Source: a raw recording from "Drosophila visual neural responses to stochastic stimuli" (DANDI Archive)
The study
The authors alter ion channel expression in single neuron types of the motion-detection circuit in the fly optic lobe, and ask how the timing of excitatory and inhibitory inputs to the direction-selective T4 and T5 cells relates to the speed tuning of motion detection. Mi1 is one of the excitatory medulla inputs to T4 (light edges).

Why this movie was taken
It is one of many recordings made to measure visual responses of Mi1 in control and manipulated flies. This is a living female Drosophila melanogaster with RNAi against the calcium channel cacophony in Mi1. Mi1 neurons express GCaMP6f (brighter when calcium rises), imaged by two-photon microscopy (930 nm). One greyscale panel, fixed contrast, 1 px smoothing, enlarged 2x. The clip runs 0 to 59.69 s (195 frames, each the average of 4 raw frames, about 0.31 s apart, assuming the stated 13 Hz; the series header says 3 Hz). It is an excerpt (raw frames 3621-4400 of 11576). Visual stimuli were used, but what was shown during this clip is not stored. Stored frames appear already motion-corrected; jumps or black margins may remain, and stripes or uniform flicker are probably stray stimulus light. No bleaching correction; scale and orientation not recorded.

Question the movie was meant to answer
How does calcium in Mi1 neurons with cacophony knockdown change over time during visual stimulation, and where in the field?

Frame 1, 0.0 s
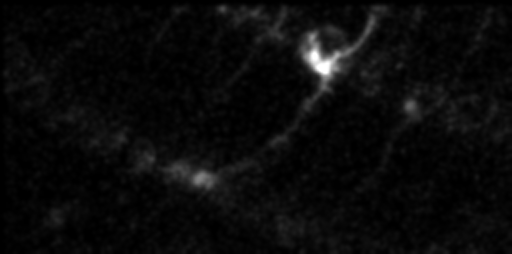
Mi1 neurons are columnar cells of the medulla, roughly one per point in visual space, and each sends a thin neurite through the layers with tufts of branches, classically around M1, M5 and M9–10. From other work, L1 terminals release glutamate in the dark, which inhibits Mi1; when light rises, that inhibition lifts, Mi1 depolarises, calcium enters, and its terminals release acetylcholine onto T4 dendrites in M10. L1 is not the only brake: Mi1 keeps its light responses when its own glutamate-gated chloride channel is removed, with GABA contributing (PMC6845231), and GABAergic C2 feedback lowers its gain and sharpens its timing (PMC13211874). Cacophony is the pore-forming subunit of the main presynaptic calcium channel, so its knockdown tests how far this channel shapes the size and timing of Mi1's calcium signals, and so the input that tunes T4 to speed.

At this moment one Mi1 neurite dominates: GCaMP6f is brightest in a curled, branched tuft, and a thin process continues from it on both sides, reaching dimmer swellings that are probably another arbor layer. A neighbouring cell shows only a small varicosity on a faint process, and diffuse signal elsewhere probably comes from other columns partly outside the focal plane. Which tuft is M1, M5 or M9–10 cannot be settled without orientation. One frame also cannot separate high calcium from strong GCaMP expression, large membrane volume or good focus, so whether this cell is resting or responding remains open.

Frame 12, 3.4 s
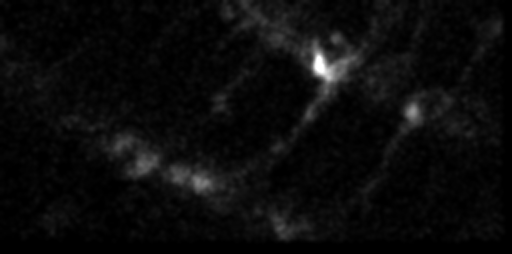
At least two Mi1 columns probably show separate calcium episodes. The dominant cell stays bright, with fluctuations, until 1.5 s, then loses about two fifths of its tuft signal by 2.5 s, with its upper and lower neurite and nearest swelling falling together. A fall of this speed is within reach of GCaMP6f, and could mean that inhibition, from L1 or from GABAergic feedback, returned to this column. Over the same period a third column lights up: its lower swelling roughly triples from 0.0 to 1.5 s, its thin neurite and upper branches brighten too, and all remain above their starting level as the dominant tuft fades. The joint change of these three parts suggests one separate Mi1 cell. Uniform stray light or bleaching would not produce such different courses.

The dominant cell then recovers from 2.5 s, tuft and nearest swelling together. This begins before the tissue shifts at 3.4 s, so it is probably a real rise, although the altered tuft and weak upper neurite at 3.4 s suggest some change of depth as well. The neighbour's varicosity and lower swelling also brighten at that last step.

If these are calcium changes, some signalling survives cacophony knockdown, but how much was lost needs control flies.

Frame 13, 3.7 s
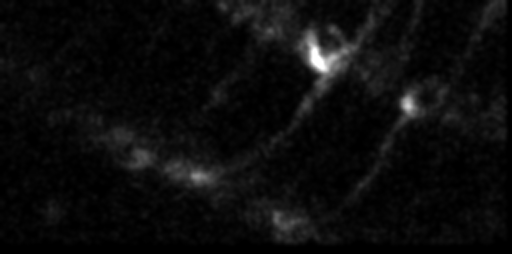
Calcium probably rises in the neighbouring Mi1 neuron, on top of a partial return of the tissue to the imaging plane. Within 0.3 s the neighbour's varicosity brightens by about 40% and its lower swelling by more than half, and the neurite joining them strengthens. The dominant tuft gains only about 16%, while its nearest swelling and the third column's swelling dim. GCaMP6f can rise this fast, and refocusing alone would not easily favour one cell in two separate layers.

The dominant cell's modest gain is less secure. Its upper neurite, weak at 3.4 s, becomes traceable again and the tuft regains its elongated, branched outline as the displaced tissue settles, so depth probably accounts for part of it.

The clearer view also shows the columnar plan: both neurites run roughly parallel from an arbor in one layer toward swellings in another, and the neighbour's process heads for the separate swelling below it, probably its own arbor because both brighten together. One rise cannot show what cacophony knockdown changed.

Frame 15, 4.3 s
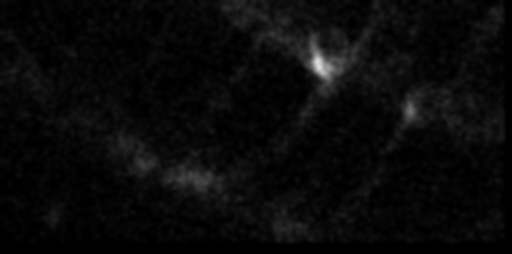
Both Mi1 neurons dim together over about 0.6 s, along with their neurites and the swellings they lead toward. Falling calcium is possible: GCaMP6f can decay this fast, and inhibition returning to both columns after a shared light decrease could lower calcium in every layer. However, the tissue is still displaced, and it shifts and blurs further during these frames. The tuft and the neighbour's varicosity move slightly, the neurites fragment, and the swellings blur into their surroundings. The third column's swelling fades as well, so the loss is shared by three columns; depth and calcium cannot be separated here.

The order is uneven. The dominant tuft loses about a third of its signal in all, mostly by 4.0 s. The neighbour's varicosity loses nearly half, mainly afterwards, yet its own lower arbor has already dropped by 4.0 s. Because even the parts of one cell are out of step, this order cannot be read as response timing or as an effect of cacophony knockdown.

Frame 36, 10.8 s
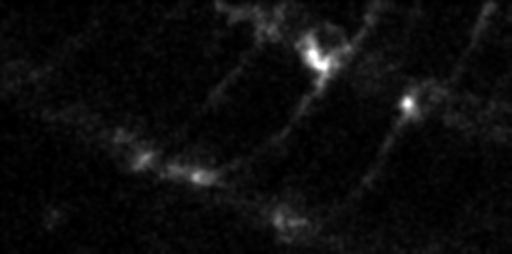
Three Mi1 columns now change out of step, the best evidence so far for calcium signals set by each column's own input. By 6.5 s the neighbour has about doubled from its level near 4.5 s, in the varicosity, the neurite on both sides and the swelling it leads to, while the dominant tuft keeps fading to a low near 7.4 s. The neighbour's gain is not a plateau: separate peaks near 5.2, 6.5 and 7.4 s each last less than a second. By 8.6–9.8 s the dominant tuft, its neurite and its nearest swelling have recovered as the neighbour weakens. A third column rises in turn, its farther swelling gaining about fivefold between 8.3 and 9.8 s. The neighbour then jumps at 10.5 s and the dominant cell follows at 10.8 s, perhaps from a shared light increase.

Covariation across layers suits depolarisation spreading through a small neuron, and supports the neighbour's swelling being its own arbor. Tilted drift is a poor explanation, because the tissue holds position from about 5 s.

If these are calcium changes, cacophony knockdown leaves substantial signalling, through residual cacophony or other channels.

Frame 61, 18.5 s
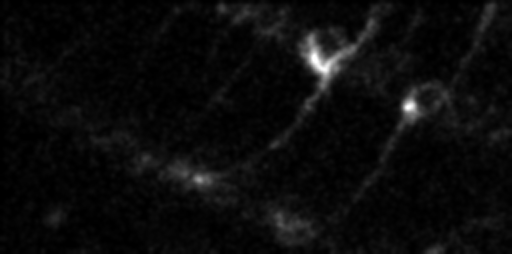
The two Mi1 neurons first peak apart and then rise together, so each seems to follow its own input without a fixed alternation. The dominant tuft peaks at 11.1 s and falls by almost half to 12.0 s, while the neighbour climbs to about twice its 11.4 s level by 12.9 s, in varicosity, ring-like arbor, neurite and lower swelling. A shift and blur between 11.7 and 12.9 s may distort the sizes. By 14.8–16.0 s the dominant tuft, neurite and nearest swelling are bright and the neighbour has lost two thirds of its signal; these frames are steady.

At 17.5 s both cells jump. Within 0.3 s the dominant cell gains about half and the neighbour nearly doubles, each from upper neurite to lower arbor, and the dominant cell is at its brightest so far. The tissue does not move or sharpen, and the third column barely changes, so a calcium rise in both cells is the best reading, perhaps from a light increase reaching both columns. Both then ease by 18.5 s.

The swelling farthest from the dominant neurite fades while that cell stays bright at 16.0 s, as expected if it belongs to the third column. Cacophony knockdown has not abolished abrupt, whole-cell rises.

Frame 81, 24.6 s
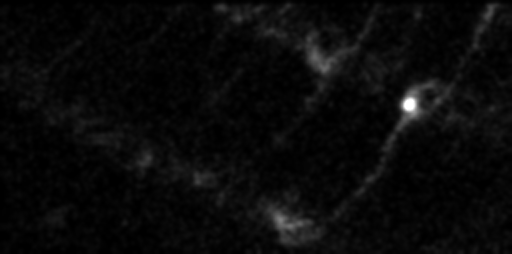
The two Mi1 neurons diverge again, probably because calcium falls steadily in the dominant cell while it rises twice in its neighbour. Between 22.5 and 24.6 s the dominant tuft, its neurite and its nearest swelling lose more than half their signal. The neighbour's varicosity doubles from 22.2 s to a peak at 23.1 s, drops by about a third to 24.0 s, and recovers almost fully by 24.6 s; its ring-like branches, neurite and lower arbor follow. Changes along both whole cells fit depolarisation or inhibition spreading between layers, and different courses fit columns receiving different visual input. Both cells stay sharp and in place here, so drifting focus is an unlikely cause.

Earlier in the interval they were briefly joined, both brightening at 19.1 s. The dimming near 20.6 s is weaker evidence, because the tissue shifts and blurs then. Even so, the neighbour rebounds by 20.9 s while the dominant cell keeps falling until 21.2 s, so movement alone does not set both signals. With cacophony knocked down, the neighbour's calcium signal can still rise and fall within about a second.

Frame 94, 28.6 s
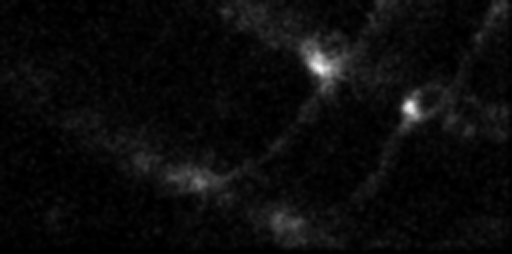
The dominant Mi1 neuron probably receives a fresh burst of excitation, or release from inhibition, near the end of this interval. After a small lift at 25.2 s, its tuft fades to its lowest level so far at 26.8 s and stays low until 28.0 s. By 28.6 s, only 0.6 s later, the tuft has gained more than twofold, and its neurite and nearest swelling are bright too. The neurite now runs continuously into that swelling, which supports the swelling being this cell's own arbor.

The neighbour follows a different course. Its varicosity, neurite and lower arbor drop sharply by 25.2 s, fast but within reach of GCaMP6f decay. At 26.8 s, exactly when the dominant cell is lowest, the varicosity jumps by about 70% in one step with its lower arbor. This rise comes before the tissue moves, so it is probably calcium. It stays high until 28.0 s, dips at 28.3 s as the dominant cell starts up, and rebounds at 28.6 s. Tissue shift and blur from 27.1 s make the sizes of these last changes uncertain.

Fast, whole-cell rises evidently remain possible despite cacophony knockdown.

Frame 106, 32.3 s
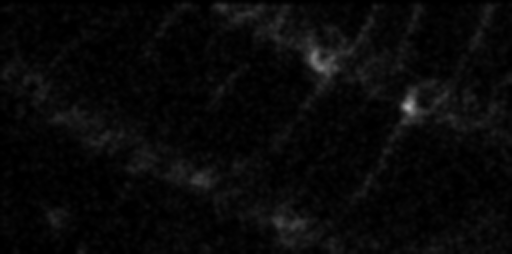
Both Mi1 neurons complete calcium rises, with different numbers of peaks, and then fall together. The neighbour's varicosity and neurite are strongest at 28.9–29.2 s, ease by about a quarter, and reach an equally high second peak at 30.8 s. The dominant tuft and the neurite on both sides hold a middling level and then climb to a single peak at 30.5 s, within one frame of the neighbour's second. Both cells then lose well over half their signal by 32.0–32.3 s, leaving a faint ring of branches in the dominant tuft. The thin neurites and ring-like branches stay resolved, so lower calcium explains this dimming better than lost focus. Returning inhibition in both columns is a probable cause, though the stimulus is unknown.

The farther swelling in the lower layer rises on its own between 29.2 and 29.8 s and stays bright at 31.7 s as both cells fall, which supports its belonging to another column. A faint process between the two cells also emerges then, so the decline is not uniform across the field.

The 28.6 s jump, seen in a blurred plane, was not the full response: the clearer peak came two seconds later. Despite cacophony knockdown, the rise reaches the fine neurite as well as the tuft.

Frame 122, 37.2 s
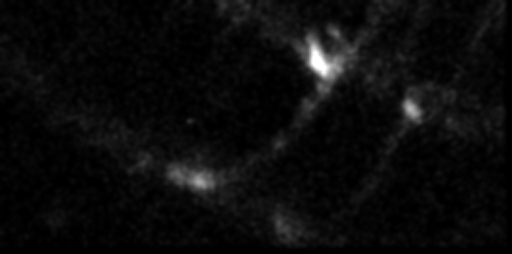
At least three Mi1 columns now show separate calcium episodes, consistent with each following its own visual input. The dominant cell rises within a second of its low: by 33.2 s its tuft, both stretches of neurite and nearest swelling have about doubled together while the neighbour is weak. It then fades to a low at 35.4 s, as the neighbour's varicosity, ring-like branches, neurite and lower arbor strengthen to a peak at 35.1 s. Close to that moment the third column reappears, with upper branches, a short stretch of neurite and a separate lower swelling brightest at 34.8 s, then fading by 35.7 s. This supports the farther lower-layer swellings belonging to other Mi1 cells.

The dominant cell climbs again, roughly tripling from 35.4 to 36.6 s while the neighbour eases. The tissue is still in place, so this is probably a real rise. The further step to 37.2 s, when the tuft and neurite look thicker and altered, comes with renewed tissue movement and may be exaggerated. Cacophony knockdown leaves repeated whole-cell rises, but their normal size and speed remain unknown without controls.

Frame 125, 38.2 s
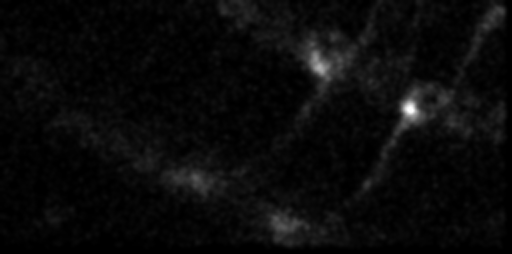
Calcium probably falls in the dominant Mi1 neuron while it rises in its neighbour, completing an exchange within about one second. The dominant tuft dims at every step to about half, along with the neurite below it and the nearest swelling, a gradual decline that GCaMP6f can follow. The neighbour's varicosity climbs by about half until 37.8 s and then roughly holds. Its ring-like branches and the neurite on both sides strengthen as well, and its probable lower arbor brightens too, as expected if depolarisation spreads through the whole cell.

The smooth decay supports the bright tuft at 37.2 s as largely a real calcium peak. Some depth change remains likely, because the tissue is displaced throughout and the dominant cell's upper neurite stays visible and looks thinner while its tuft fades.

Different light histories in the two columns could produce these opposite changes, perhaps with inhibition returning in one and lifting in the other. Cacophony knockdown has not abolished this fast, column-specific signalling.

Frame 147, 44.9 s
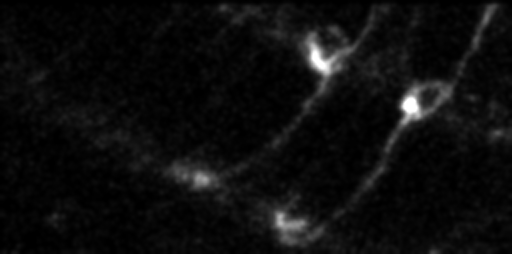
The neighbouring Mi1 neuron rises first and the dominant cell joins it at the end, so the two are bright together by 44.9 s from staggered starts. Before this the neighbour is active in bursts, near 39.1, 40.6 and 41.5–41.8 s, while the dominant cell shows smaller peaks near 39.4, 40.3 and 41.8 s. Both are low around 42.5–42.8 s. The neighbour then nearly doubles by 44.3 s, in varicosity, ring-like branches, neurite and lower arbor, while the dominant cell hardly changes. Within the next 0.3 s the dominant cell almost doubles too, from tuft to lower arbor. The tissue is still and sharp, so a delayed calcium rise in the second column is the best explanation.

A fourth column, beyond the neighbour, has its own burst at 40.6 s: its tufts more than double for about a second, and a separate lower swelling brightens with them. The columns are therefore active at different times.

The neurites can now be followed almost continuously, confirming each cell's lower arbor. Each neurite continues past the upper tuft but seems to end in the lower arbor, so these are probably M5 and M9–10, the layers I left unassigned at first. If so, calcium still rises near the output onto T4 despite cacophony knockdown.

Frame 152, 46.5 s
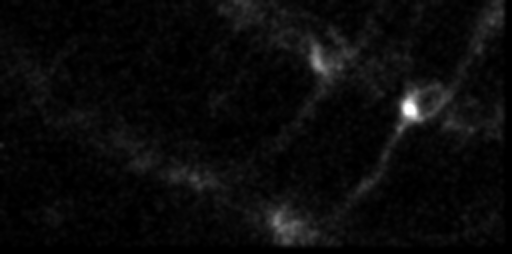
The joint Mi1 activity splits again: calcium probably falls in the dominant cell but stays high in its neighbour. The dominant tuft and the neurite below it strengthen by about a quarter until 45.2 s. They dip at 45.5 s and partly recover at 45.8 s, then fall to less than half by 46.5 s along with the cell's lower arbor. The neighbour's varicosity stays strong throughout, losing only about 15%, and the neurite leading down from it remains traceable. This is easiest to explain if excitation is withdrawn from, or inhibition returns to, one column and not the other.

Depth change accounts for part of it. The tissue shifts from 46.2 s, and at the end the dominant cell's upper neurite is lost and the neighbour's lower arbor is dimmer and more diffuse. The neighbour's varicosity is also bright enough to hide modest changes at this contrast.

The separate endings match the separate starts, so the bright moment at 44.9 s was probably two overlapping column responses. Both remain possible with cacophony knocked down.

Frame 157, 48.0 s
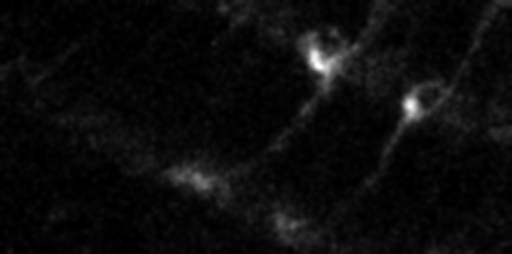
Calcium probably rises through the dominant Mi1 neuron before it falls in its neighbour, so the two responses overlap briefly instead of switching at one instant. The dominant tuft stays low until 47.1 s, then doubles over the next 0.9 s, regaining its ring of branches and the neurite on both sides. Its lower arbor is clearly brighter by 47.7 s, so the rise reaches the probable output layer as well. The neighbour's varicosity stays near the display ceiling through 47.7 s, then drops by about 30% within one frame, along with its descending neurite and lower arbor.

The tissue is displaced and blurred until 47.4 s, so refocusing probably exaggerates the dominant cell's rise. It explains the final exchange less well, because both cells can be traced at 47.7 and 48.0 s yet change in opposite directions. Inhibition lifting in one column and later returning in the other would fit, though the stimulus is unknown.

Despite cacophony knockdown, whole-cell calcium rises still develop within a second.

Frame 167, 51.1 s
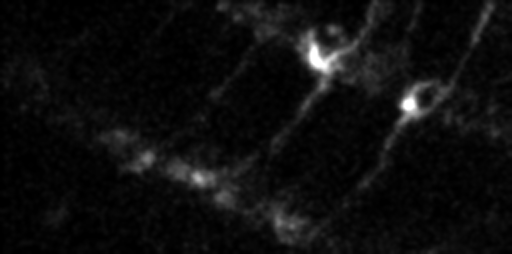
Calcium probably rises across at least three Mi1 columns by 51.1 s, from staggered starts. The dominant cell first falls: its tuft is still strong at 48.6 s, then loses about half, with its neurite and lower arbor, to a low around 49.8 s, while the neighbour's varicosity stays comparatively bright. A third column's lower swelling emerges abruptly at 49.5 s, about tripling from its 48.9 s level, and its thin neurite becomes clear by 51.1 s. The neighbour has a brief rise of its own at 49.8 s, falls back, and jumps again at 50.8 s, with ring-like branches and neurite. The dominant tuft, neurite and lower arbor recover from 50.2 s and more than double.

The dark tissue between columns stays dark, which argues against uniform stray light, and the tissue neither moves nor sharpens markedly over the last second, so focus is a weak explanation. A common light increase reaching columns with different recent histories would fit; so would separate inputs that happen to overlap. Cacophony knockdown still permits rises reaching the probable output layer in several columns.

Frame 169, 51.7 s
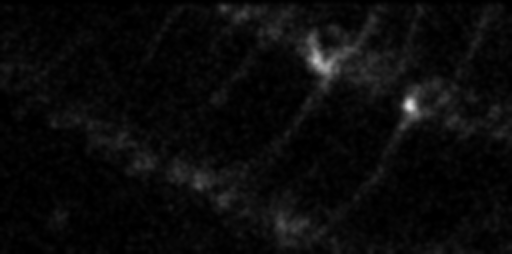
At least three Mi1 columns dim together within 0.6 s, probably because calcium falls in all of them. The dominant tuft loses almost half its signal in two similar steps, its lower arbor more than half. The neighbour's varicosity drops by more than a third by 51.4 s and a little further by 51.7 s, and its ring-like branches, both stretches of neurite and lower arbor fall by similar fractions. The third column's lower swelling also loses more than half. Inhibition returning to several columns after a light decrease could do this, and GCaMP6f can decay at roughly this rate.

Depth is a less likely cause. The tissue stays in place, the parts of each cell fall in proportion, and a faint neurite in another column keeps its signal, although a slightly softer image at 51.7 s may add to the loss.

The near-simultaneous decline fits a shared change in input, but three independent falls could also coincide. This decay cannot be used to judge the effect of cacophony knockdown.

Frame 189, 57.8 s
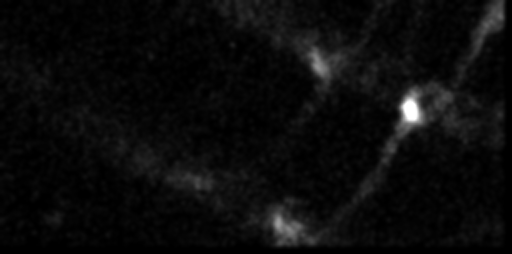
Calcium probably rises in the neighbouring Mi1 neuron in two steps, while the dominant cell has smaller swings of its own. The dominant tuft rebounds at 52.0–52.3 s and falls by more than half at 52.9 s. The neighbour's varicosity is weakest at 53.2–53.8 s. By 55.1 s it has about doubled, together with its loop of branches, the neurite on both sides and its lower arbor, while the dominant tuft changes little before falling. Both cells are sharp then, so excitation, or release from inhibition, limited to one column is the best explanation. A third column's lower swelling about triples near 55.7 s as the neighbour eases.

The second step starts at 56.3 s and climbs to the neighbour's strongest signal so far at 57.8 s, more than twice its 56.0 s level in both varicosity and lower arbor. Much of the climb comes while the tissue is displaced: the neurite looks thicker, the loop blurs and the dominant tuft changes shape, which may exaggerate the end. However, the rise begins before the tissue moves and runs through the whole cell, so it is probably mostly calcium. The lower arbor's rise and fall with the varicosity again suggests that the signal reaches the probable output layer despite cacophony knockdown.

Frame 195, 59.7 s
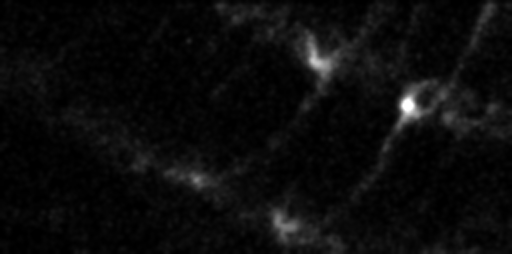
Calcium probably rises in the dominant Mi1 neuron as it eases in its neighbour, one more exchange between the two columns. The dominant tuft is low from 58.2 to 58.8 s, then gains about 70% in a single frame at 59.1 s and roughly holds. Its descending neurite and lower arbor brighten too, until the neurite can be followed almost to that arbor. The neighbour's neurite is strong on both sides of the varicosity at 58.2 s and fades by about a third by 59.7 s, and its lower arbor by about a quarter. The varicosity's bright core shrinks but stays at the display ceiling, which hides how far calcium falls there. The column beyond the neighbour brightens briefly near 58.8 s.

The neighbour's loop and neurite are sharp and the tissue is in place from 58.2 s, so lost focus explains its decline poorly, and the strong signal in that sharper view supports the 57.8 s rise as real.

Across the minute, Mi1 columns with cacophony knocked down probably still produce repeated, largely independent calcium rises reaching the likely output layer. Whether these are smaller or slower than normal needs control flies shown the same stimulus.

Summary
Mi1 neurons carry light-increase signals through the medulla to T4: when inhibition lifts, chiefly L1's glutamate with GABA contributing (PMC6845231), Mi1 depolarises and calcium rises. Here each main cell runs from an upper neurite through a ring-like tuft, probably M5, to a lower arbor, probably M9–10.

The dominant cell was bright at 0.0 s while its neighbour was faint. The neighbour then rose near 6.5 s as the dominant cell fell. Opposite changes recurred at 12–16, 22.5–24.6, 35.4–38.2 and 47.7–48.0 s, but the cells also peaked together at 17.5, 30.5–30.8, 44.9 and 50.8–51.1 s. The jump at 17.5 s was the dominant cell's brightest moment. There was no fixed alternation: over the minute the two signals were essentially uncorrelated. A third column brightened at 1.5, 9.8, 34.8 and 51.1 s, and a fourth at 40.6 s. The neighbour was brightest at 57.8 s and still strong at 59.7 s.

Within a cell, tuft and lower arbor rose and fell almost in proportion (correlation about 0.95), as expected if depolarisation spreads through a small neuron. The tissue shifted seven times, near 3.4, 12, 20.5, 28, 37.5, 47 and 57.5 s, which blurs individual changes there but did not consistently brighten or dim either cell.

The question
The movie answers this partly. Calcium in Mi1 with cacophony knockdown probably swings about fourfold, repeatedly, over a fraction of a second to a few seconds, in at least four columns and largely independently. The signal appears in upper tufts, neurites and lower arbors. The best evidence is that parts of one cell covary while different cells do not, including when the tissue is still; focus or stray light would not sort signals by cell. Independence also argues against full-field light being the only driver: local stimuli, local circuit activity or spontaneous fluctuations remain possible. Without the stimulus record, these changes cannot be called visual responses or timed against light.

Recordings of other flies do not settle the effect of knockdown. Typical swings were about threefold in three knockdown flies, including this one, and four- to fivefold in two controls imaged in similar layers, with similar durations. A third control, showing mainly another layer, swung about twofold. Stimuli, labelling and depth were not matched, so this difference is only a hint, and frames 0.31 s apart would miss small timing differences.

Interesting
First, the tufts of both main cells curl around a dark core, clearest when each is bright (the neighbour at 44.9 s, the dominant cell at 51.1 s). In the larval medulla Mi1 occupies the outer zone of the column around R8 and R7 (PMC12346307), so the core may hold the column's central axons, perhaps R7 or L1. The shape is fairly certain, the occupant a guess. Two-colour labelling, or tracing in an electron microscopy connectome, would test it.

Second, the balance across columns shifted over the minute. From the first third to the last, the neighbour gained about 70% and the column beyond it about 40%, while the dominant and third columns lost about a quarter. A graded change across the field could be a change in visual input, adaptation or a slow tilt in depth. Confidence is low, though bleaching cannot explain the gains. Volumetric imaging with a calcium-insensitive red marker and repeated stimuli would separate these.

Third, lower arbors followed their tufts closely despite knockdown. Residual cacophony or other calcium channels could carry this. Covariation is well supported, the channel unknown. Measuring remaining cacophony, knocking down other channels and pairing calcium with voltage imaging in each layer would test it.

